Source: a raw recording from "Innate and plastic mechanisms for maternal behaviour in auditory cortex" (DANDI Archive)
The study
Pups away from the nest emit ultrasonic distress calls, and virgin female mice can come to retrieve them while co-housed with a mother and litter. The authors imaged calcium in excitatory or inhibitory neurons of female auditory cortex while playing pure tones, pup calls, or calls morphed faster or slower, to ask how much sensitivity to calls is innate and how experience and oxytocin shape it.

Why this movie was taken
It samples inhibitory neurons in a pup-experienced (co-housed) virgin, mouse EV31 (C57BL/6), left auditory cortex in vivo, during calls with altered inter-syllable intervals. Two-photon imaging, one grey panel; a cell brightens as its calcium rises with firing. The indicator's name is not recorded. The clip runs 0 to 58.62 s (230 frames, about 0.26 s apart), from raw frames 331-564 of 820, so it starts partway through the recording. Sound times are not stored, so changes cannot be tied to particular calls. Each frame is a running mean of 5 frames (1.3 s), lightly smoothed, which blurs fast events; fine flickering grain is photon noise. Contrast is fixed. Motion and bleaching are uncorrected. The scale is unknown; the view may be rotated or mirrored.

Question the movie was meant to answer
Do inhibitory neurons change brightness while morphed calls are played, and if so which cells, when and for how long?

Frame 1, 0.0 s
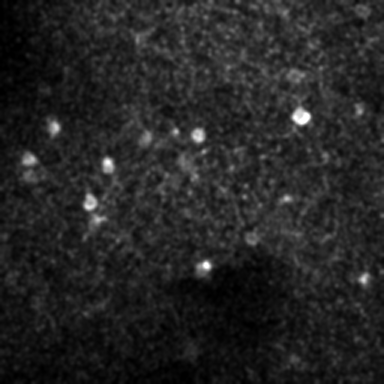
Inhibitory neurons in the auditory cortex of a co-housed virgin female carry the calcium sensor here. Only about a dozen somata stand out, well separated, as expected for GABAergic cells, which in mouse cortex are a minority of neurons. The mesh between them is probably mostly their labelled dendrites and axons, and short processes leave the brightest soma. The dim patch below the central cells is probably a surface vessel blocking light.

When such a cell fires, calcium enters through voltage-gated channels and the sensor brightens, then fades over roughly a second as calcium is pumped out. In other auditory cortex work, these cells are driven by thalamic and local excitatory input, and their GABA release sharpens the timing and tuning of excitatory neighbours. The experiment asks whether calls with altered syllable intervals recruit them, and so whether inhibition helps set which call rhythms the cortex accepts.

At this moment the cells differ widely in brightness: one is by far the brightest, several are moderate, and others are faint, a few of them rings with the sensor largely excluded from the nucleus. One averaged frame cannot separate firing from differences in sensor expression or depth, so it only gives a reference for later changes.

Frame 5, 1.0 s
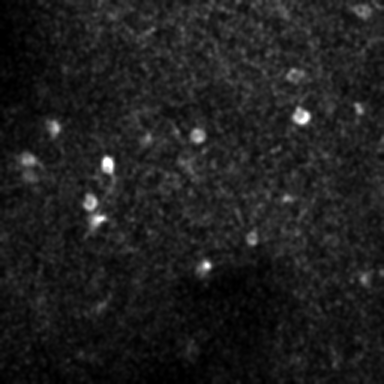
Two neighbouring inhibitory neurons gain calcium while much of the surrounding network loses it, so activity here is shifting between cells, not rising together. The oval soma in the left-hand cluster brightens from the first frames, and a process curving away from it becomes clearer. The angular cell just below the ring-shaped neuron climbs steadily to 1.0 s, but the ring-shaped neuron between them shows no lasting rise, which argues against a general gain in light. Probably both cells fired spikes, opening calcium channels; the 1.3 s averaging stretches their onset, so their order is uncertain.

Meanwhile the mesh of processes loses about half its excess signal across the whole field, and the round central cell, the cell at the edge of the dark patch and the pair at the far left fade with it; the lower far-right neuron fades most. Because so many cells and their processes dim together while the tissue stays in place, this is probably calcium being cleared after shared activity that began before the clip. A small shift in focal depth could contribute. Whether a call drove any of it is unknown.

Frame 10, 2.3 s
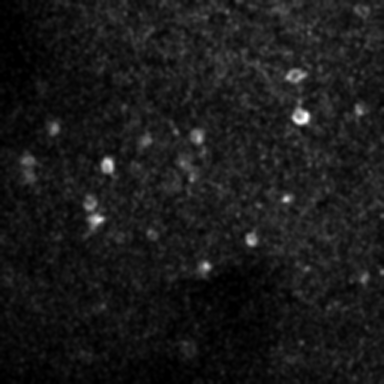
The oval neuron probably stops firing and begins to clear its calcium: its soma stays bright until about 2.0 s and has dimmed by 2.3 s, while the angular cell falls less. The ring-shaped neuron between them fades earlier, losing nearly half its signal between 1.0 and 2.3 s, so the three cells do not follow one shared time course. The round central cell, the cell at the dark patch's edge and the far-left pair keep fading along with the mesh, which extends the shared decline.

Against this decline, the diamond-shaped neuron above the brightest soma, the small cell to the right of centre and the round neuron above the dark patch all brighten over about a second; the round neuron peaks near 2.0 s. Firing could explain this, but a shift in focal depth is also possible. Faint rings appear near the angular cell from about 1.5–1.8 s, the brightest soma shows a clearer dark nucleus and a process above it, and the oval cell's process disappears before its soma dims. These opposite changes therefore cannot yet be counted as call responses.

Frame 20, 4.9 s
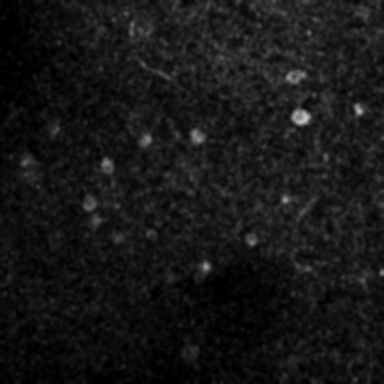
The angular and oval neurons probably clear much of their calcium after firing, and the shared activity present at the start finishes dying away. The angular soma drops most steeply by about 3.1 s and is faint by 4.9 s; the oval neuron fades more slowly, and the adjoining ring-shaped neuron loses another quarter and then levels off. The round central cell and the patch-edge neuron ease down more gently, while the far-left pair and the lower far-right neuron become dim. The mesh reaches its lowest level by about 3.6 s and stays there. The cell left of the round central neuron does not fall, so a simple loss of light does not explain the decline.

The imaging plane is probably moving too, so these fades cannot be read as calcium alone: thin processes come into view above the central cells and to the right of the small cell there, and persist. The process between the diamond-shaped neuron and the brightest soma is lost, that soma's nucleus looks less hollow, and the hazy patch below the round central cell fades.

The neuron left of the round central cell and the small one at the far right brighten gradually. Either could be firing, or just entering focus, so neither is a secure call response.

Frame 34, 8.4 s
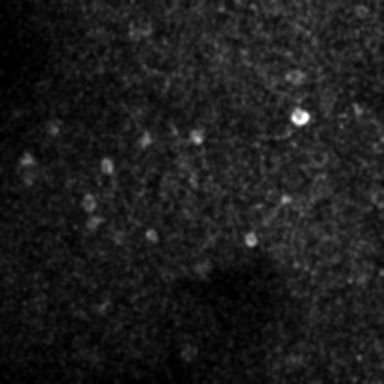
A new bout of shared activity probably begins just before the end of this interval, after several quiet seconds. From 4.9 to 7.9 s the mesh of labelled processes stays flat; then between 7.9 and 8.4 s it brightens by about a third across the whole field while the tissue holds its position. The brightest soma, the round cell above the dark patch and the small cell right of the angular neuron gain more than the mesh around them, while the upper far-right neuron does not rise, so a general gain in light is a poor explanation. In another labelled interneuron population, such a diffuse signal reports the collective discharge of the cells whose processes form it (PMC6338468), and the same probably holds here. A change in depth may add to it, since a process reappears from the brightest soma.

Before that, the plane seems to drift. The neuron at the upper edge of the dark patch fades mainly between 5.4 and 6.1 s, and the diamond-shaped and far-right neurons dim by 7.9–8.4 s. The process to the right of the small right-of-centre cell is lost around 6.1–6.7 s, returns at 7.2–7.9 s, then gives way to another process; calcium clearance alone would not swap one neurite for another.

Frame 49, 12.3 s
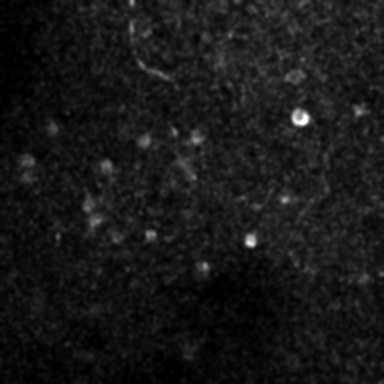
The shared activity probably peaks near 9 s and then subsides, with the round neuron above the dark patch and the small cell right of the angular neuron as its clearest somatic participants. The mesh reaches about one and a half times its quiet level at 9.2 s and is back near baseline by about 12 s; both cells are brightest at 9.2–9.7 s, the brightest soma is raised with them, and all but the last have dropped clearly by 11.0 s. Both then recover by about 12 s, the round cell strongly and the small one partly, without a second rise in the mesh. The angular neuron has its own peak near 11.0 s, and the neuron at the dark patch's edge rises slowly to 12.3 s. This staggering fits separate bouts of firing at least as well as one common drive.

Focus still changes. The brightest soma's neurite persists to 9.7 s and is nearly gone by 10.2 s, as a long process beyond that soma comes into view, then fades after 11.0 s. The long curved neurite beside the faint soma near the upper border, visible earlier at about 5–8 s, returns by 11.0 s and stays. Its return while the mesh dims suggests the plane is revisiting a depth. A sound response remains possible but untestable.

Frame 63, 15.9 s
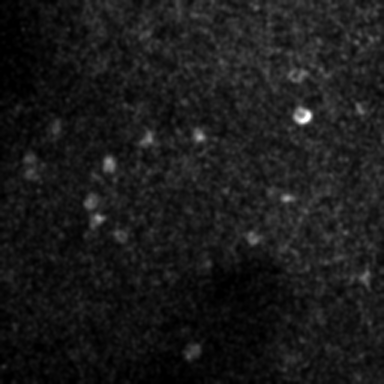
The imaging plane probably slides to another depth around 13 s, so most of these inhibitory neurons change because a different slice of them is being sampled. The long curved neurite is present at 12.8 s and gone by 13.6 s, so this return lasted about two seconds, and the haze below the round central cell vanishes with it. Somata across the field also shift sideways together by a small fraction of their width, which supports tissue motion, while the mesh stays at its quiet level.

The round cell above the dark patch loses much of its signal by 13.6 s, then fades slowly to 15.9 s. The cell at the patch's edge and the small one right of the angular neuron nearly disappear by about 14.6 s. Calcium clearance could contribute, especially in the round cell, but focus alone could explain all three.

Meanwhile the oval neuron becomes clearer, the cell beyond the dark patch gradually emerges, and the lower far-right neuron takes on a branched outline, probably its proximal dendrites. The brightest soma keeps its hollow nucleus and strong rim. No call response is secure here.

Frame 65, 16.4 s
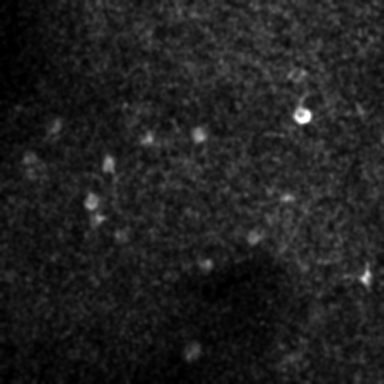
The lower far-right inhibitory neuron probably fires, filling its soma and proximal dendrites with calcium, as a wider bout of activity sweeps the network. Its branched outline is already in view and keeps the same shape; within that outline the soma changes little to 15.9 s and then roughly doubles by 16.4 s, with its dendrites brightening too. The same slice growing brighter in place favours calcium over refocusing, and since each frame averages 1.3 s the underlying rise is probably larger, compatible with a burst of spikes.

Over the same half second the mesh brightens by more than a third across the field while the tissue holds its position, the ring-shaped and round central neurons gain signal, and the neuron at the dark patch's edge reappears. The angular and upper far-right neurons do not share the rise, so this is not a general gain in light. Shared excitation is therefore likely, whether from sound, arousal or spontaneous activity.

Some focal change remains possible, because the brightest soma's neurite returns and thin processes emerge near it and below the oval neuron.

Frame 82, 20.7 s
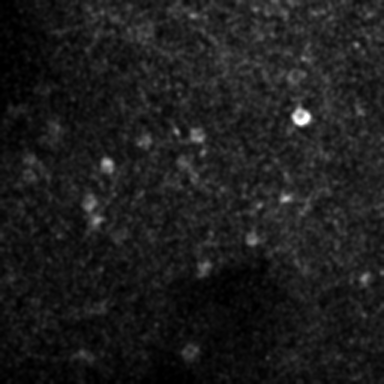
The network stays active through most of this interval, while two groups of inhibitory neurons trade places within it. The mesh is near its height at 17.2 s, eases by 19.2 s, rises again to 20.2 s and then falls, never returning to its quiet level. From 17.2 to 18.4 s the ring-shaped neuron, the cell at the dark patch's edge and the round cell above the patch are strong, while the angular neuron and the cell beyond the patch are weak. By 19.2 s the balance has swung toward the second group, and the ring-shaped and edge cells fade further by 20.7 s. Different cells joining successive bouts could produce this, but the tissue also slides gradually sideways and the brightest soma loses its upper neurite as a faint one appears on its opposite side, so a changing plane could as well.

The lower far-right neuron peaks around 17 s, loses its dendrites by about 18 s, and its soma fades over about three more seconds. This fits a burst followed by calcium clearance, although its decline overlaps the first group's.

The small right-of-centre cell brightens sharply between 18.4 and 19.2 s and has partly faded by 20.7 s. This may include a calcium rise, but nearby neurites emerge with it, so focus remains possible.

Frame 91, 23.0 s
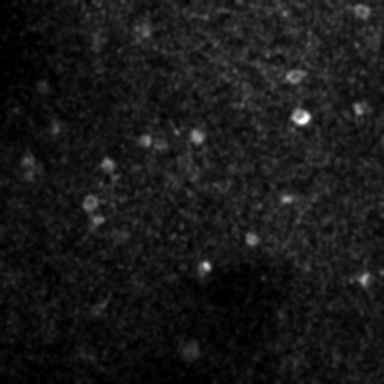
The shared activity ends around 22–23 s, and the imaging plane probably moves to another depth as it does. The mesh holds about a third above its quiet level until 22.0 s and is nearly back to it by 22.5–23.0 s; the angular neuron and the cell beyond the dark patch, raised with it, fade over the same second, which fits calcium clearance as well as refocusing.

Other cells go the opposite way. From about 21.5–22 s the cell at the dark patch's edge and the lower far-right neuron brighten, and the diamond-shaped and upper far-right neurons climb over about a second. The ring-shaped neuron does not brighten, though it regains a clear rim around its nucleus. Shared firing could raise these cells, but a hollow soma emerges in the corner above the diamond-shaped neuron, another faint soma appears beside the neuron left of the round central cell, the neurites near the small right-of-centre cell disappear, and the brightest soma's rim becomes lopsided. Those changes favour a new tissue slice.

The oval neuron peaks near 21.5 s, while the network is still active, then fades as a process appears below it. It may have fired briefly, but this is not a secure call response.

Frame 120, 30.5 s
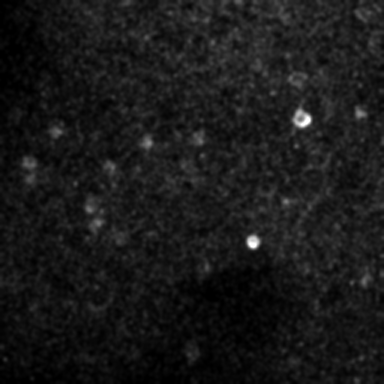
The round inhibitory neuron above the dark patch probably fires a strong burst of spikes, giving the most convincing single-cell calcium rise so far. It dims slowly to a faint ring by 26.6–27.9 s, then climbs from about 28.5 s to become one of the brightest cells by 29.2 s, its dark nucleus filled in, peaks near 29.7 s and is only slightly weaker at 30.5 s. These last frames span about one averaging window, so calcium stays high for over a second, through continued firing or slow clearance. The mesh stays flat throughout, so this cell acts largely alone and not as part of a field-wide bout.

The tissue slides sideways by a small fraction of a soma's width between about 28 and 30 s, so some refocusing accompanies the onset. Earlier, the patch-edge and lower far-right neurons fade by 26.6 s and the curved neurite below the uppermost left cell comes and goes; the diamond-shaped neuron weakens as the burst begins. Yet the round neuron roughly triples and far exceeds its earlier peaks, while most neighbours hold steady or dim, so refocusing alone is a poor explanation. Without sound times, a call response remains unproven.

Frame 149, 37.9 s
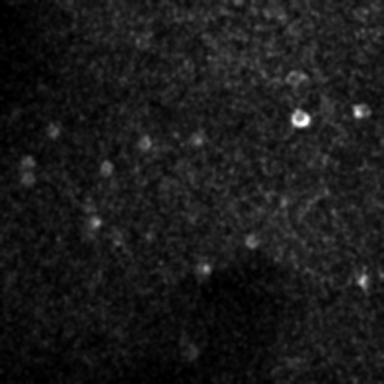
The round neuron above the dark patch probably keeps firing, or fires a second burst, and then stops and clears its calcium. After the slight dip at 30.5 s it is bright again at 31.2–31.7 s, then falls to a dim ring with a dark nucleus by 33.0–33.3 s and stays low to 37.9 s. Calcium has been high for more than 3 s, which suggests more than one brief volley. The drop takes about one averaging window, so the true clearance may be faster, and it happens while the tissue holds its position, which favours calcium over focus.

A shared bout probably accompanies the second peak: between 30.5 and 31.7 s the mesh brightens by about a quarter across the field, the patch-edge and lower far-right neurons each more than double and the upper far-right neuron also jumps. They fade after about 32 s with the mesh. The patch-edge and lower far-right neurons weaken further by 36.6 s and rise again by 37.9 s without the round neuron, so they are not simply paired with it.

The diamond-shaped neuron peaks around 34.3–35.3 s as its process toward the brightest soma reappears, suggesting refocusing. The upper far-right neuron rises again by 34.3 s and stays raised, with firing or focus both possible. No change can be tied to a call.

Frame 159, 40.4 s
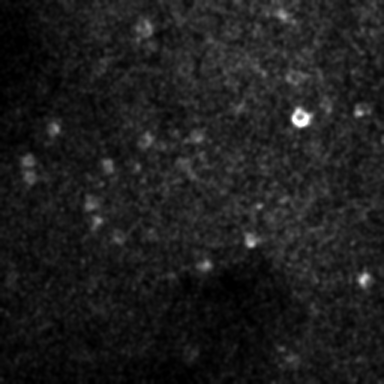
Two short bouts of shared activity probably pass through the network here, while the tissue makes its largest sideways slide so far. The mesh brightens by about a quarter at 38.1–38.7 s, dips, and rises again from about 40 s. With the first bout the upper far-left neuron nearly doubles by 39.2 s and the cells below it gain too; with the second, the lower far-right neuron and the cell at the dark patch's edge recover by 40.4 s.

Somata shift together between about 37.5 and 39.5 s, so some changes are a new slice being sampled. A previously faint soma near the upper border becomes distinct by 39.7 s and stays, and an irregular bright body emerges farther along that border by 40.4 s. The curved neurite right of centre fades by 39.2 s as the brightest soma's upper neurite emerges, while the ring-shaped neuron grows clearer.

The upper far-right neuron loses much of its raised signal by 39.2 s, during the slide, and stays low; clearance and focus both fit. The round neuron above the dark patch holds steady until 39.9 s, then brightens on one side by 40.4 s. It may be starting to fire again, with the second bout, but it remains below its earlier burst, and no call response is secure.

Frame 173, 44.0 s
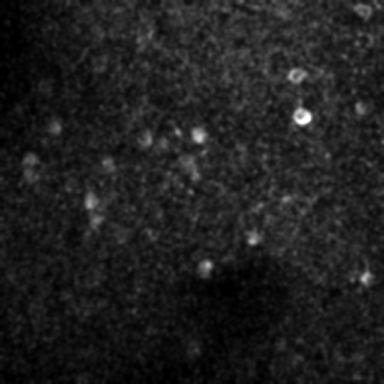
The round central inhibitory neuron probably takes in calcium as it fires, while a wider bout of activity starts around it and the imaging plane continues to slide. Its soma stays modest until 42.5 s, then climbs to a filled, bright disc by 44.0 s, while the neuron to its left changes much less. This selective early rise favours spiking, but a neurite beside it emerges around 42.2–42.7 s and is reduced to a short piece by 44.0 s, and somata shift sideways together from about 43.3 s, so refocusing could contribute.

The ring-shaped neuron roughly doubles from 43.3 to 44.0 s, as the mesh begins to brighten across the field; this may be the start of shared recruitment. Elsewhere the tissue slice changes. The diamond-shaped neuron gains a crisp rim around its nucleus from 41.7 s, as the brightest soma's upper neurite reappears. The uppermost left cell fades after 42.5 s and is almost lost by 44.0 s, when a hollow soma returns in the corner beyond the diamond-shaped neuron.

The lower far-right neuron fades steadily from its peak near 41.7 s as a thin process appears above it, so clearance and focus both fit. None of these changes can be linked to a call.

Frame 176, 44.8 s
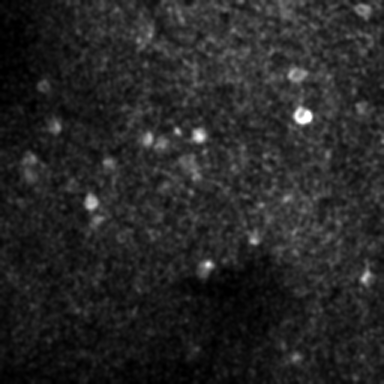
The network enters its broadest bout of shared activity since the clip began: the mesh of labelled processes brightens across the whole field, from about 1.5 to 1.9 times its quiet level, and many inhibitory neurons gain calcium with it. The ring-shaped neuron climbs steadily to a bright, filled body, the round central neuron rises further, its left neighbour gains more than half and a faint soma emerges between them. The patch-edge neuron and the far-left cells brighten too, and two barely labelled bodies, one at the far left and one below and beyond the dark patch, come into view. In another interneuron population such a diffuse signal reads out the cells' collective discharge (PMC6338468), which fits these cells rising together.

The rise is not uniform. The angular neuron gains little, and the round neuron above the dark patch and the upper far-right neuron do not rise although the mesh around them does, so a general gain in light is a poor explanation. The tissue has nearly finished its sideways slide, so focus may still help: the uppermost left cell returns as a thin ring and the brightest soma's upper neurite fades. The cause of the bout, whether sound, arousal or spontaneous activity, cannot be told without sound times.

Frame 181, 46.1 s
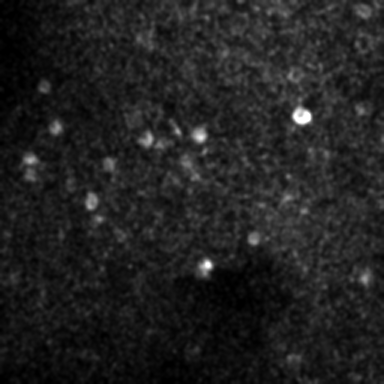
The shared bout stays at its height until about 45.8 s and then starts to subside. The mesh remains near 1.9 times its quiet level to 45.8 s and has lost about a third of the extra signal by 46.1 s. The left neighbour of the round central neuron holds bright to 45.8 s and dims with it, while the ring-shaped neuron fades earlier and regains its dark nucleus, as calcium clearance would do. The patch-edge neuron and the upper cell of the lower far-left pair keep climbing, so the cells leave the bout at different times. The round central neuron has stayed bright for about 2 s, longer than the averaging window, through continued firing or slow clearance.

A small focal change probably adds to this between about 45.3 and 45.8 s, although the tissue's sideways position is steady. The diamond-shaped neuron falls to a faint ring while the mesh around it is still bright, a ring-shaped soma with a dark nucleus becomes clear nearby, toward the corner, and the short piece beside the round central neuron lengthens into a rod-like neurite. The lower far-right neuron loses its thin process and fades. No link to a call can be made.

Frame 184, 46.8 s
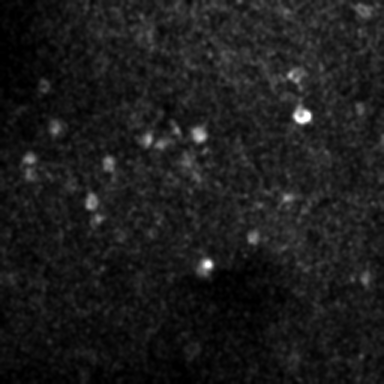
The shared bout dies away quickly: the mesh falls from about 1.6 to 1.2 times its quiet level in 0.7 s while the tissue hardly moves, so calcium is probably being cleared from many processes at once. The left neighbour of the round central neuron, the lower far-right neuron and the faint far-left soma fade with it. The round central neuron stays bright with only slight dimming, now nearly 3 s after its rise, through continued firing or slow clearance, and the patch-edge neuron has just passed its peak.

The diamond-shaped neuron goes the other way, probably coming back into the imaging plane, though a calcium rise could add to it. Its soma brightens step by step, mainly on one side, and a thin process between it and the brightest soma becomes clearer, as the ring-shaped soma toward the corner disappears and the uppermost left cell thins to a ring. That exchange supports reading the diamond-shaped neuron's fall at 45.3–45.8 s as mainly focal. The faint soma between the round central neuron and its left neighbour stays clear as the nearby rod-like neurite fades. No call response is secure.

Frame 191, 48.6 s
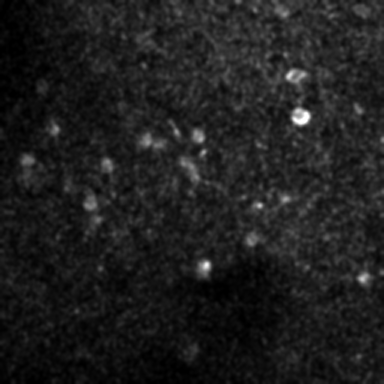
The network quietens and then starts to recover, while the imaging plane probably slides between about 47.1 and 48.1 s. The mesh reaches its low at 47.4–47.6 s and is climbing again by 48.6 s. The round central neuron weakens over the same period, about 4 s after its rise, and the oval and patch-edge neurons dip and then regain signal by 48.6 s, the edge cell strongly. Calcium clearance followed by renewed firing could explain these dips, but the slide prevents timing the end of any cell's firing.

Somata shift together and the slice changes: the haze below the round central neuron sharpens into an elongated body with a thin process, so it was probably an out-of-focus neurite or soma edge. The rod-like neurite sharpens, the soma near the upper border returns, and the diamond-shaped neuron regains a crisp rim around its nucleus. The lower far-right neuron gains steadily from 46.8 to 48.1 s, so its rise is equally ambiguous.

The round neuron above the dark patch dims slightly by 47.4–47.6 s, but the mesh and the patch-edge neuron are fading then too, so this does not mark the end of a burst of its own. No call response is secure.

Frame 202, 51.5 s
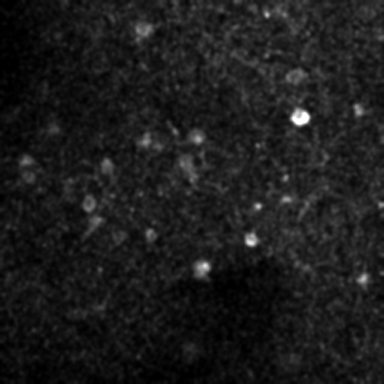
Another field-wide bout of activity probably passes through these inhibitory neurons, peaking near 49.4–49.7 s. The mesh rises to about 1.7 times its quiet level and falls to about 1.3 by 50.7 s. The patch-edge, round central and oval neurons rise and fall with it, and the tissue moves little at the peak, so shared firing explains this better than refocusing.

The round neuron above the dark patch follows a different course. It gains gradually from about 48.6 s and is still climbing at 51.5 s, to a compact, filled body, after the mesh, the round central neuron and the patch-edge neuron have passed their peaks. That selectivity favours its own continued firing, although the small cell right of the angular neuron also emerges late, a pairing seen near 9 s.

Focus probably changes after the peak: the diamond-shaped neuron fades to a faint ring by about 50.2 s, and the brightest soma's upper neurite is clear from then until 50.9 s and weaker by 51.5 s. From 50.4 s the angular neuron sharpens from haze into a body with a slanting process, by 50.9 s another soma is distinct near the upper border, and the elongated body below the round central neuron blurs. No call response is secure.

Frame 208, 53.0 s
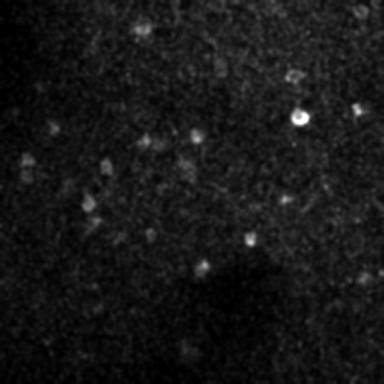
The round neuron above the dark patch probably reaches the top of its calcium rise and begins to clear it. It peaks at about 52.2 s and has lost more than a quarter of its signal by 53.0 s, while the mesh finishes returning to its quiet level and the patch-edge neuron fades alongside. The round neuron peaks after the field-wide bout, so it does not simply follow the network, but shared dimming with the edge cell leaves a part for focus.

The imaging plane probably also shifts, mostly by 52.5 s. Two compact spots near the small right-of-centre cell, probably neurite cross-sections, fade from 51.7 s and are nearly gone by 52.5–52.7 s, while that cell itself persists. As they go, hollow or faint somata emerge in the corner beyond the diamond-shaped neuron and well to its left, and the diamond-shaped neuron regains a crisp rim. Calcium clearance could dim the spots, but would not readily reveal new cell bodies.

The upper far-right neuron brightens from 52.5 s, so firing is possible, but it rises with this exchange. The ring-shaped neuron fills in and gains a pointed tip, which fits a slice past its nucleus at least as well as calcium entry. No call response is secure.

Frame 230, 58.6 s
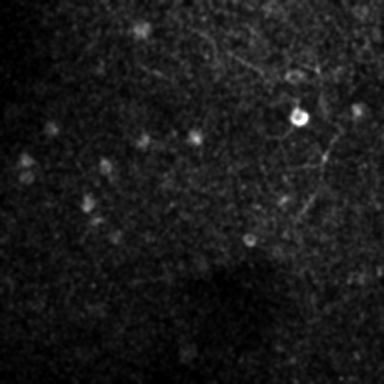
The round inhibitory neuron above the dark patch probably stops firing and finishes clearing its calcium, dropping to a dim ring with a dark nucleus by 54.0–54.8 s and staying there. That makes firing around 51.5–52.2 s more plausible. The patch-edge neuron dims at the same time, so focus may contribute, but it partly recovers by 55.8–56.8 s while the round neuron does not.

A weak shared bout may follow: around 56 s the mesh rises by less than a fifth as the patch-edge and upper far-right neurons gain, the hollow soma in the corner brightens, and the ring-shaped neuron climbs from about 55 s, stays high to 57.1 s and then fades.

The imaging plane then probably slides again, mostly after 57.6 s. A branched, beaded neurite emerges right of the brightest soma, other processes appear near the diamond-shaped neuron, and a thin process leaves the underside of the brightest soma. Meanwhile the patch-edge neuron and the faint soma beside the left neighbour of the round central cell are lost. Dendritic calcium could light one neurite, but not readily this exchange.

Overall, the round neuron's burst at about 29–32 s remains the best single-cell candidate for firing, and the bout near 45 s the clearest shared one; no call response can be established.

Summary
Inhibitory neurons in auditory cortex probably turn sound-driven excitation into GABA release that shapes their neighbours' timing. Spiking lets calcium in through voltage-gated channels and brightens the sensor, then clearance dims it. Two processes are mixed over these 58.6 s. The first is shared activity: the mesh of labelled processes is about twice its quiet level at 0.0 s, fades by about 4 s, and brightens across the whole field near 9, 17–21, 32, 39–41, 45 and 49 s, by 1.3 to 1.9 times. In the largest bout, at about 43.5–46.5 s, the ring-shaped neuron, the round central neuron, its left neighbour, the patch-edge neuron and several faint cells rise too, while others do not, so neither a gain in light nor a single focal shift explains it well. The second is tissue motion: somata slide sideways together near 12.5–15, 28–30, 37.5–39.5, 43–44.5 and 47–48 s, and neurites and somata replace one another then and at other times, including after 57.6 s.

The round neuron above the dark patch is the best candidate for firing by one cell. It is a dim ring at 0.0 s, raised near 2 and 9–12 s, faint by 26.6–27.9 s, intensely filled from about 29 to 32 s, and a dim ring again by 33.3 s. It peaks less strongly at 52.2 s and falls by 54 s. The lower far-right neuron brightens in place, dendrites included, at 16–17 s.

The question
The movie answers this partly. Inhibitory neurons probably do change their calcium, both singly and together. The round cell above the dark patch stays above half its peak for about 3.4 s (28.9–32.3 s) while the mesh is flat at its onset. Many cells share bouts lasting roughly 1–3 s, longer around 17–21 s. The oval and angular neurons peak before 2.5 s and clear over the next one to two seconds. Which of these include a part from focus is uncertain, and durations are blurred by the 1.3 s averaging. Without sound times, the movie cannot show whether calls or altered intervals drove any change. This mouse's recording during pure tones also has whole-field swings, so such swings alone are not evidence of a call response.

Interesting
1. The mesh rises and falls in step across the field, often within half a second and while the tissue is still. In striatal cholinergic interneurons, such a diffuse signal reads out the cells' collective discharge (PMC6338468). Sound, arousal or spontaneous network events could each drive it here. Shared brightening is certain, its neural origin likely, its trigger unknown. Logged sounds, silent trials, pupil and movement records would separate them.

2. The round neuron above the dark patch rises with the mesh near 9 s, alone at 29 s, and after the mesh near 52 s. It may join network bouts and also fire on its own, but returning focus could contribute, and uneven episodes do not establish a rhythm. Confidence is moderate for 29 s and low for the rest. Motion-corrected traces aligned to sounds would test it.

3. The brightest soma keeps a strong rim, usually around a dark nucleus, yet its brightness varies almost two-fold, largely with the mesh. It may fire tonically and follow the network, or simply express more sensor. A calcium-independent second fluorophore would separate these and measure focal shifts, which elsewhere alter thin structures far more than somata (PMC7318612).

